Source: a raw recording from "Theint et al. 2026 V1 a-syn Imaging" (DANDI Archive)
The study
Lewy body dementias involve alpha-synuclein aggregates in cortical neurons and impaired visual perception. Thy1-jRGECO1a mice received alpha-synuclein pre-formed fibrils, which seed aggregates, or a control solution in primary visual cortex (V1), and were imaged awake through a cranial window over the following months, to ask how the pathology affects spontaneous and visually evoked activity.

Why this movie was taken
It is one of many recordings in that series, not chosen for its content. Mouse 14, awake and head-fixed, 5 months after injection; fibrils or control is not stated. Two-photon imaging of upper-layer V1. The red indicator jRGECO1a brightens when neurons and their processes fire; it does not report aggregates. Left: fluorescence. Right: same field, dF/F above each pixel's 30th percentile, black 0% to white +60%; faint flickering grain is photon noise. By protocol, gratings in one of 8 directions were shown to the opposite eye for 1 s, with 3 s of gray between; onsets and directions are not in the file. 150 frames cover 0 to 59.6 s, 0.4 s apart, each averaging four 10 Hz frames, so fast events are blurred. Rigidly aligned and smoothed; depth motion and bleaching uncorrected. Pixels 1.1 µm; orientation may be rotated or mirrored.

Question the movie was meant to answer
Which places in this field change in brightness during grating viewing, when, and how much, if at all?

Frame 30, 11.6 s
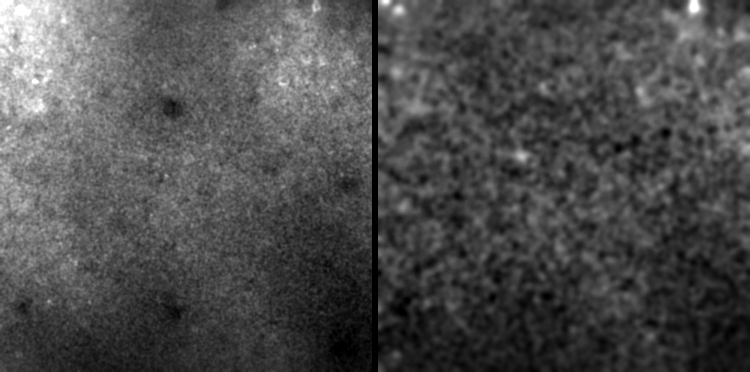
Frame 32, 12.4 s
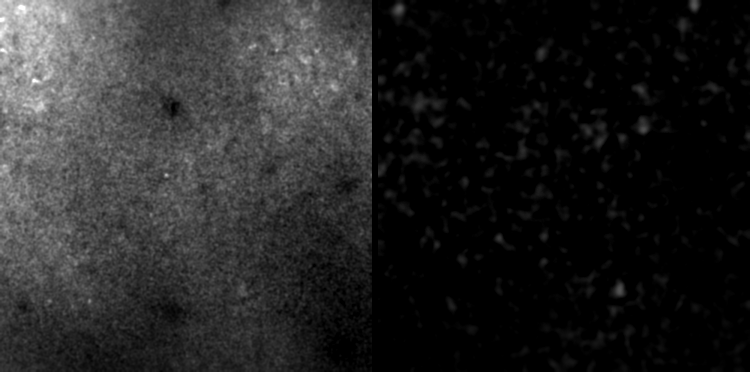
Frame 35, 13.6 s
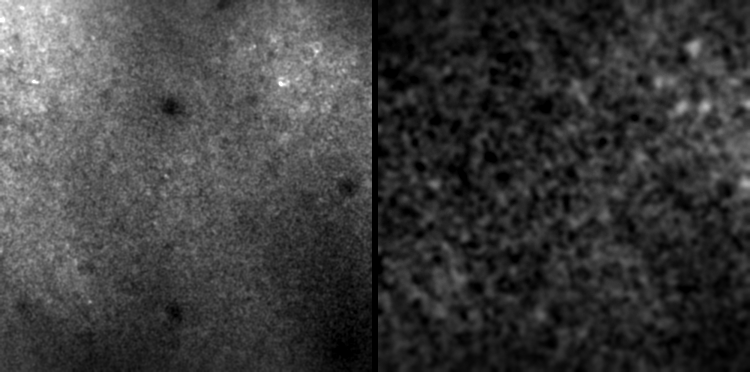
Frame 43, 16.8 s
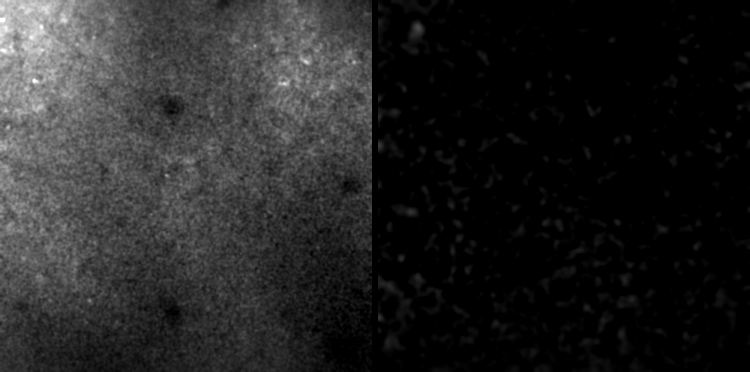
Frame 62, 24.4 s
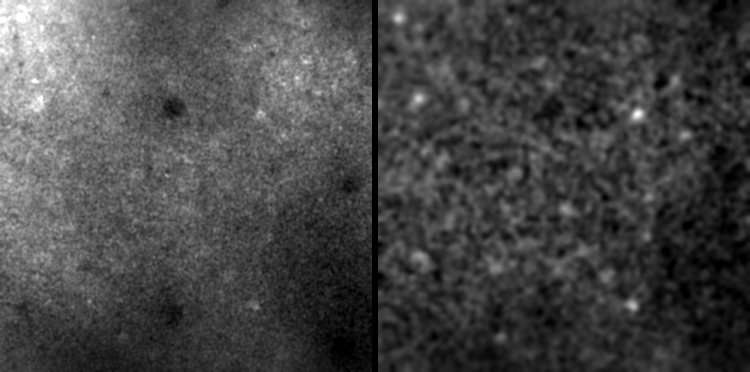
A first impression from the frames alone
Corner neuron recurs every ~16 s, half the 32 s direction cycle, as an orientation-tuned cell would. Seen: the same corner spot is raised at 11.6-12.4 s, is near or at the display limit at 27.2-28.0 s, is raised again at about 44.0 s, and brightens at 59.2-59.6 s. That is four appearances spaced by about 16 s. The notes and summary list only its 32 s repeat. Inference: if eight directions run in 45-degree steps at 4 s each, 16 s separates opposite drift directions of one orientation. This cell would then respond to both directions of its preferred orientation, unlike the cells that return only after 32 s. Caution: the 11.6 and 44.0 s events fall in the largest field-wide rises, the cell lies at the field edge, and a nearby spot at 24.4 s does not fit the series.

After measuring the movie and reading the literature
One cell flashes every 16 seconds during gratings
While a mouse watched moving stripes, one visual-cortex cell at the edge of the view lit up four times about 16 s apart, half the time after which the field's response pattern repeated; an ordinary cell that answers one stripe angle moving either way would do this, but the stripe directions are not recorded, so that reason is untested.

The test that would decide the meaning of this finding, matching the events to the stimulus log, cannot be run, because directions and onsets are not in the file. What follows is therefore a secure observation and a less secure reading.

One of 68 spots, a soma at the edge of this V1 field, becomes bright at 11.6, 27.2, 43.6 and 59.2 s. It keeps its place to about a pixel, and after neuropil correction the four events hold its eleven brightest frames. The intervals are 15.6, 16.4 and 15.6 s. Shuffles corrected for choosing both cell and lag give p 0.003-0.0075. One smaller rise of the same cell, at 34.4 s, does not fit, so 4 of 5 events do.

Artefact explains little. The cell ignores a field-wide rise at 8.0 s and is strong at 59.2 s when the field is nearly flat. Sideways shifts are below half a pixel. The third event is weaker evidence: image sharpness drops at 43.6-44.0 s and the field rise is greatest there. The 24.4 s spot is a separate place 9 px away. Averaging and excerpting blur onsets and limit us to four events, but cannot create the spacing.

A visual origin is likely. Spots follow a 4 s comb, the stimulus interval, in 4 of 4 grating movies, and far more weakly if at all in 2 spontaneous movies of this mouse. Here 6 of 6 slot pairs 32 s apart look alike, so the direction order probably repeats. Seven of 68 spots recur at 16 and 32 s, with none at the other lag pairs tested; spontaneous movies have 0 of 64.

That 16 s separates opposite directions is inference. Patterns 16 s apart are more alike than those 8 s apart (0.02 against -0.16), but only 6 of 10 pairs are positive, neighbouring slots are not alike, p ranges from 0.03 to 0.11, and 3 of 3 other grating movies show no such effect. A repeated scrambled order with two effective stimuli would look the same in this cell. The phase of its onsets helps little: it is a common phase but not the commonest.

If the reading is right (0.55), it is ordinary. Superficial mouse V1 cells often answer both directions of an orientation (PMC7092962), and Thy1-jRGECO1a mice show orientation tuning (PMC6181368). The source paper could not be read. Nothing here bears on synuclein, since the treatment is not given.

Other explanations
1. Two effective stimuli four slots apart in a repeated but scrambled order. Fits everything this cell does; against it only the weak 16 s / 8 s field profile. 0.25.
2. Spontaneous or state-linked firing, accidentally regular. For: off-phase rise at 34.4 s; local neuropil up 0.09-0.21 at event peaks; four events only. Against: p 0.003-0.0075 after correction for cells and lags; 0 of 64 such spots in spontaneous movies. 0.13.
3. Depth motion, field-wide brightening or edge effect. For: low sharpness and the largest field rise at the third event. Against: three of four events have normal sharpness; the cell ignores the 8.0 s field rise; spot is compact and fixed. 0.05 for the series as a whole.
4. Response to every fourth stimulus irrespective of direction. No evidence for it; not excluded. 0.02.

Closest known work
Nearest: PMC7092962 (opened), mouse V1 at several depths: superficial neurons respond more to the null direction, i.e. are less direction selective. Same: upper-layer V1 cells answering gratings of both directions. Differs: directions known there, no fibril model.
PMC6181368 (opened): Thy1-jRGECO1a mice, V1 layer 2/3 cells and gratings in 8 directions, with orientation-selectivity distributions. Same indicator, area and stimulus class; differs in known stimulus times and five trials.
PMC8643497 (opened): cortical circuit dysfunction after alpha-synuclein seeding; no grating tuning in the passages returned.
PMC4846379 (not opened): jRGECO1a indicator.
Left as new: nothing general, only this one unlabelled example.

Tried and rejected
Left-panel trace with subtractive neuropil: saturated, events distorted; right panel used instead. Merging the 24.4 s spot with the soma: rejected. Proof of a sequential 45-degree order: three slot windows, with and without the corner cell, ranked 6 to 27 of 105 slot pairings; suggestive only. Same statistic elsewhere: p 0.15-0.97 in 3 other grating movies, 0.26-0.61 in a spontaneous one. A fixed order in all sessions: 32 s slot similarity was 0.06 in one other grating movie (p 0.02) and -0.08 and -0.05 in two (p 0.54, 0.28), although spot autocorrelation has a 32 s comb tooth in all; not established.
Excerpting and averaging: 0.4 s averages blur onsets but cannot create 16 s spacing, and the fixed per-pixel baseline has no time course (inference). Clipping at black and white limits amplitudes, not timing. The 60 s excerpt holds under two 32 s cycles, so four events are all that can be tested; the 150 s raw recording was not available.

